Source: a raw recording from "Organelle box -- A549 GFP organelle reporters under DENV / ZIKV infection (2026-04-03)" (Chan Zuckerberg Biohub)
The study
Live A549 human lung adenocarcinoma cells, each well carrying one GFP-tagged organelle marker, were imaged in 3D every 6 h on a spinning-disk confocal, in two uninfected wells, a Dengue-virus well and a Zika-virus well.

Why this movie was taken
It is one of nine Zika-well fields (well D4) with the RPL36 marker, part of a collection for comparing organelle reporters across infected and uninfected wells; nobody chose it for what it shows. Left panel: GFP-tagged RPL36, a ribosome marker, as a maximum projection that may not span the cells' whole depth, shown with gamma 0.7 and fixed contrast; the brightest parts can saturate. Right panel: label-free phase of the same field, one plane. Scale 0.352 µm per pixel. Four frames, at 0, 6, 12 and 18 h after the first; filming began a few hours after virus was added, exact time and dose not given. No channel reports which cells are infected. Cells can move, divide or detach unseen between frames. Bleaching, drift and focus are uncorrected. Fields of one well may overlap and are not independent replicates.

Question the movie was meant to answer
In a Zika-exposed well, do the distribution or brightness of RPL36-GFP, or the cells' shape and number, change over 18 h, and does any change differ from uninfected wells?

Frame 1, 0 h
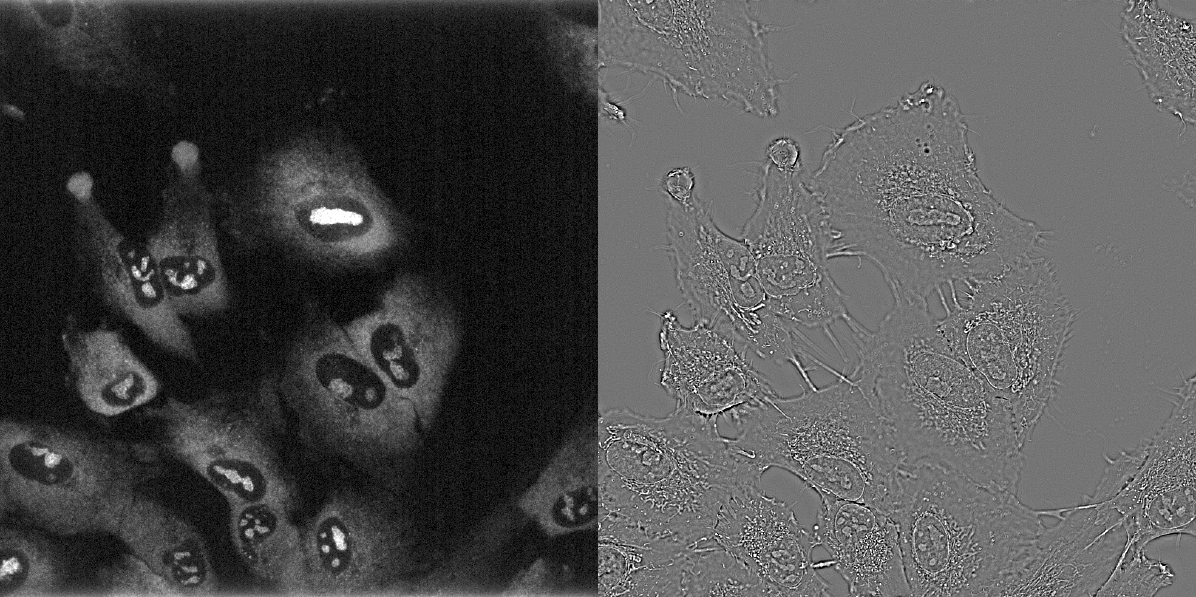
These A549 lung epithelial cells make ribosomes in the nucleolus and use them in the cytoplasm, and RPL36-GFP marks both ends of that route. RPL36, a large-subunit protein, is made in the cytoplasm, imported and built into pre-60S particles in nucleoli, then exported. Zika's RNA genome is translated by these host ribosomes at the ER, where the virus also replicates. In other work, flaviviruses repress host translation and their capsid protein can enter nucleoli, so the experiment asks whether ribosome distribution or cell survival shifts.

For now the ribosome pathway looks intact: RPL36 fills nucleoli and spreads diffusely through the cytoplasm, while the nucleoplasm between them stays dark. Nucleoli range from several lobes to one very bright bar in the largest cell. That bar could be mistaken for a metaphase plate, but it sits inside a clearly bounded dark nucleus, so the cell is in interphase.

Most cells are flat, spread and joined by thin fibres, with open substrate around them. Two neighbours each end in a rounded, RPL36-containing knob, probably a cytoplasmic bleb or a retracting tip; their similarity hints at sister cells. None of this identifies infection, and because virus is already present, this is not a pre-infection baseline.

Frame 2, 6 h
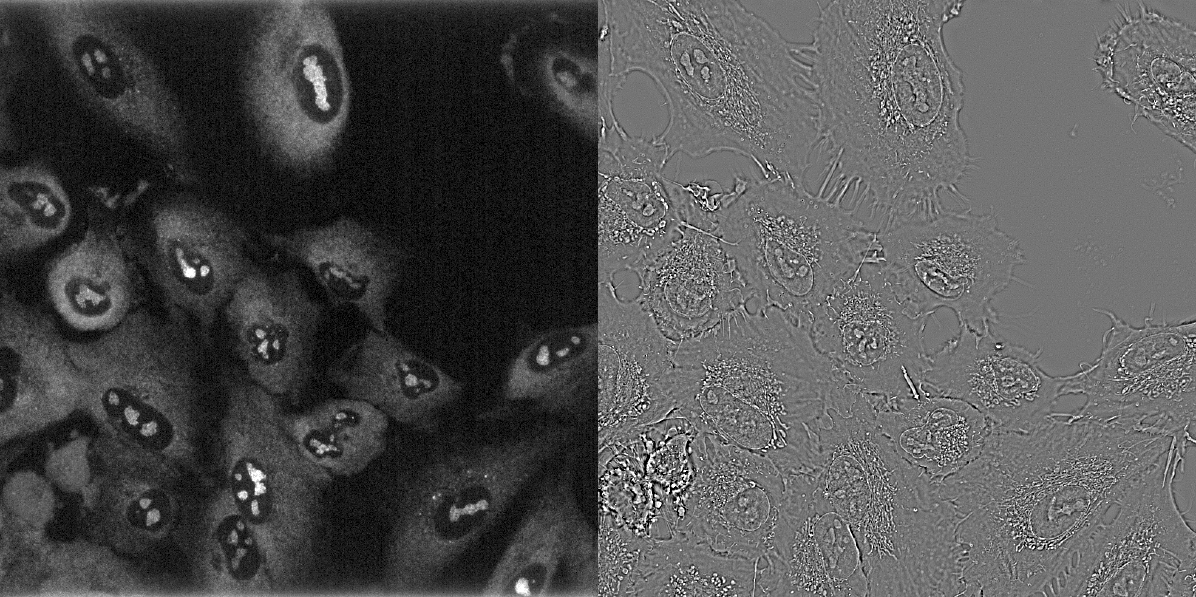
The cells keep their ribosome supply line running while they rearrange. RPL36 still fills nucleoli and the cytoplasm in nearly every cell, with no shared dimming or nucleolar dispersal to suggest that ribosome assembly has failed.

The layer is fuller: about 18 nuclei show nucleoli, against about 13 before. Division and migration into view could both add cells, and a field shift is possible because most cells cannot be matched across 6 h. The large cell with the nucleolar bar has probably moved or been displaced toward the edge. If it is the same cell, its persistent bar supports interphase. Its nucleolus no longer saturates while its cytoplasm is no dimmer, so bleaching alone does not explain the change; a different nuclear orientation or depth could. The paired knobs are gone, so they were probably transient.

At the lower left, two neighbouring round bodies, each roughly 16 µm across, hold diffuse RPL36 but no nucleoli, and phase shows blebs at their edges. They are probably two daughters finishing division: nucleoli disassemble in mitosis, which would let RPL36 spread through the cell, and blebbing is common as cells divide. Chromosomes are not visible, perhaps hidden by projection through thick cells, so a dying cell in fragments remains possible.

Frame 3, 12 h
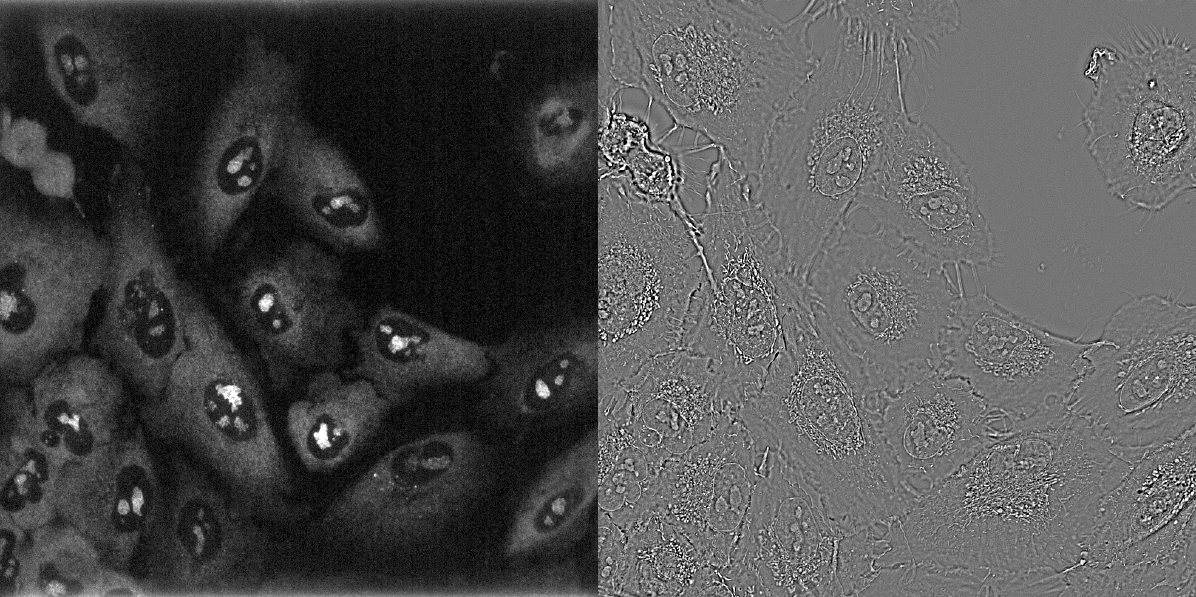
Ribosome assembly continues in most cells, with RPL36 still concentrated in nucleoli and diffuse in the cytoplasm, while the layer divides and reshuffles. The cells crowd more tightly at the lower left and total about as many as before, so nothing suggests widespread loss. Where the pair of nucleolus-free round bodies lay at 6 h, two adjoining spread cells now have lobed nuclei with nucleoli. They are probably the daughters of that division, with nucleoli rebuilt; neighbours moving in over dead remnants is the weaker alternative.

The large cell with the bright bar is gone from view. Two smaller cells now sit side by side nearby and could be its daughters. More likely it crawled out, because a fringed cell margin remains at the top edge, and these neighbours moved in.

At the upper left, another joined pair of similar round bodies holds uniform RPL36 without nucleoli and trails retraction fibres. This is probably a second cell in cytokinesis, since mitotic cells round up and leave such fibres; the lack of clear chromosome exclusion keeps death possible. A neighbouring cell has dim nucleoli and a lobed, irregular nucleus. Stress, infection or ordinary A549 variation could explain it.

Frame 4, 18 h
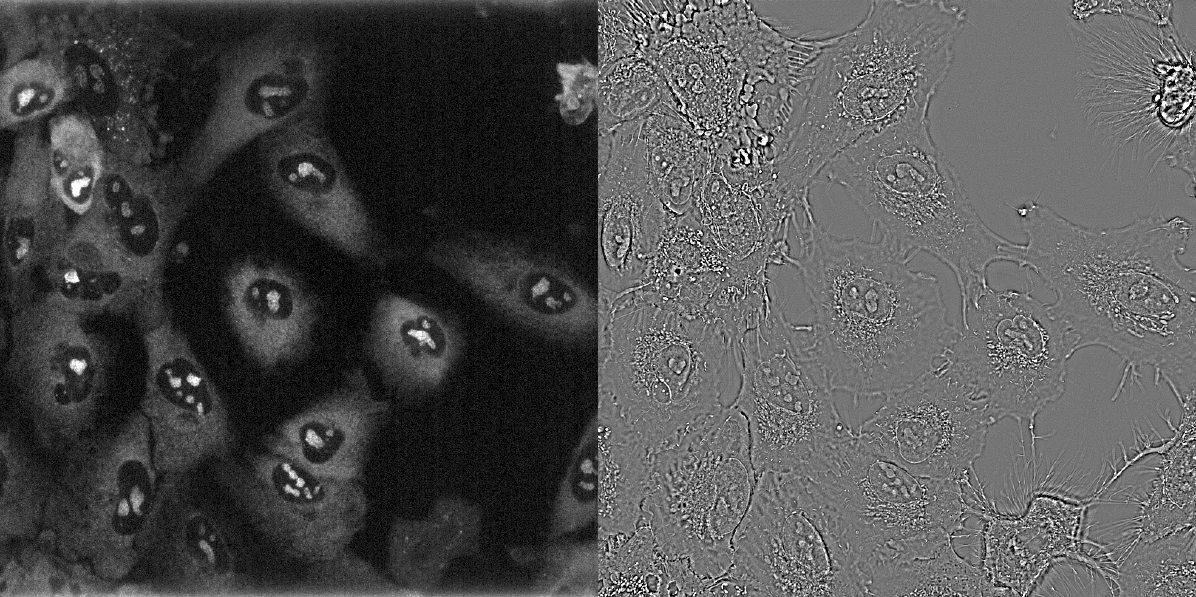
Most cells still build ribosomes, with RPL36 concentrated in nucleoli in roughly as many nuclei as at 12 h, and division probably continues. At the lower right, a contracted, angular cell with retraction fibres has diffuse, dim RPL36 and no nucleolus. A smooth central band in phase, with RPL36 about 12% lower, fits chromosomes excluding ribosomes, so it is probably in mitosis. Its dimness and bright puncta suggest that it is the puncta-bearing cell seen nearby at 12 h. In uninfected fields, similar contracted cells without nucleoli show a darker centre.

Near the 12 h pair of round bodies, two compact cells now have the brightest cytoplasm in view and nucleoli; they are probably its daughters, still thick before spreading. At the upper right, where a spread cell sat, a small coarse body holds bright, uneven RPL36 amid radial retraction fibres. Its ragged outline suggests death, but mitotic rounding remains possible because the edge cuts it off.

At the upper left, one cell has a coarse, possibly vacuolated periphery and RPL36 puncta, perhaps stressed. Zika can vacuolate cells in other work (PMC6971992), but uninfected wells also hold coarse, beaded cells. The lobed 12 h nucleus could now be the smooth two-lobed one or its scalloped neighbour, so it does not establish stress.

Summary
These A549 cells import RPL36, build it into pre-60S particles in nucleoli and export the particles to the cytoplasm, where host and Zika RNA would compete for ribosomes. At 0 h, RPL36 fills nucleoli and spreads through the cytoplasm of flat, loosely joined cells, leaving the nucleoplasm dark. By 6 h the layer is fuller, with about 18 nuclei showing nucleoli against about 13; division, migration or a field shift could explain this. Numbers then stay similar while cells crowd together on one side and rearrange.

Most cells keep this pattern through 18 h, so steady-state localisation persists, although it does not measure synthesis or export rates. The main individual events are probably divisions: paired round bodies without nucleoli at 6 and 12 h, each followed nearby by two neighbouring cells with nucleoli, and a contracted cell at 18 h with a chromosome-like central band. The upper-right cell contracts to a ragged body by 18 h, perhaps dying, and one cell has a coarse, possibly vacuolated periphery. No chromosome marker confirms the divisions.

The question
The movie answers partly. Comparing 0 and 18 h, most cells show no shared redistribution of RPL36. Typical cell brightness falls about 8%, within what focus, bleaching or cell thickness could produce. Visible nuclei rise between 0 and 6 h, then hold roughly steady. Shape changes are confined to a few cells, and most fit division.

In four fields from the two uninfected wells, RPL36 likewise stays in nucleoli and cytoplasm, brightness changes by about 0 to +10%, and visible nuclei rise roughly 1.3- to 2-fold, against about 1.4-fold here. Contracted cells without nucleoli, puncta and coarse cells occur there too. No Zika-specific change is therefore evident, but a modest difference cannot be excluded: infection is unmarked, fields of one well are not independent, and 0 h already follows virus addition.

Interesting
1. Cells probably divide and rebuild nucleoli within 6 h in a virus-exposed well: round pairs without nucleoli at 6 and 12 h give way to adjoining cells with nucleoli. Moderate confidence in division, none on infection status. The upper-right cell is ambiguous: its nucleus was soft-edged at both 6 and 12 h, so it shows no progressive nuclear failure before contracting. Test: imaging every 10 minutes with chromatin, caspase and viral-antigen reporters.

2. A large lower-right cell carries cytoplasmic RPL36 puncta at 6 h and probably at 12 h, and probably enters mitosis with them at 18 h; puncta also appear in the coarse cell at 18 h. Classical stress granules exclude 60S subunits (PMC9856671), so ribosomes in lysosomes or reporter aggregates are likelier. Uninfected cells carry puncta too. Puncta moderately confident, identity low. Test: LAMP1, G3BP1 and viral-antigen staining, with untagged cells to check autofluorescence.

3. Nucleoli range from single bars to several lobes, and their brightness does not simply follow cytoplasmic brightness. Cells may differ in ribosome production or cell-cycle stage. Similar variety appears in uninfected wells, so infection is not needed to explain it. Test: nascent-rRNA labelling with a cell-cycle reporter, in infected and uninfected wells.

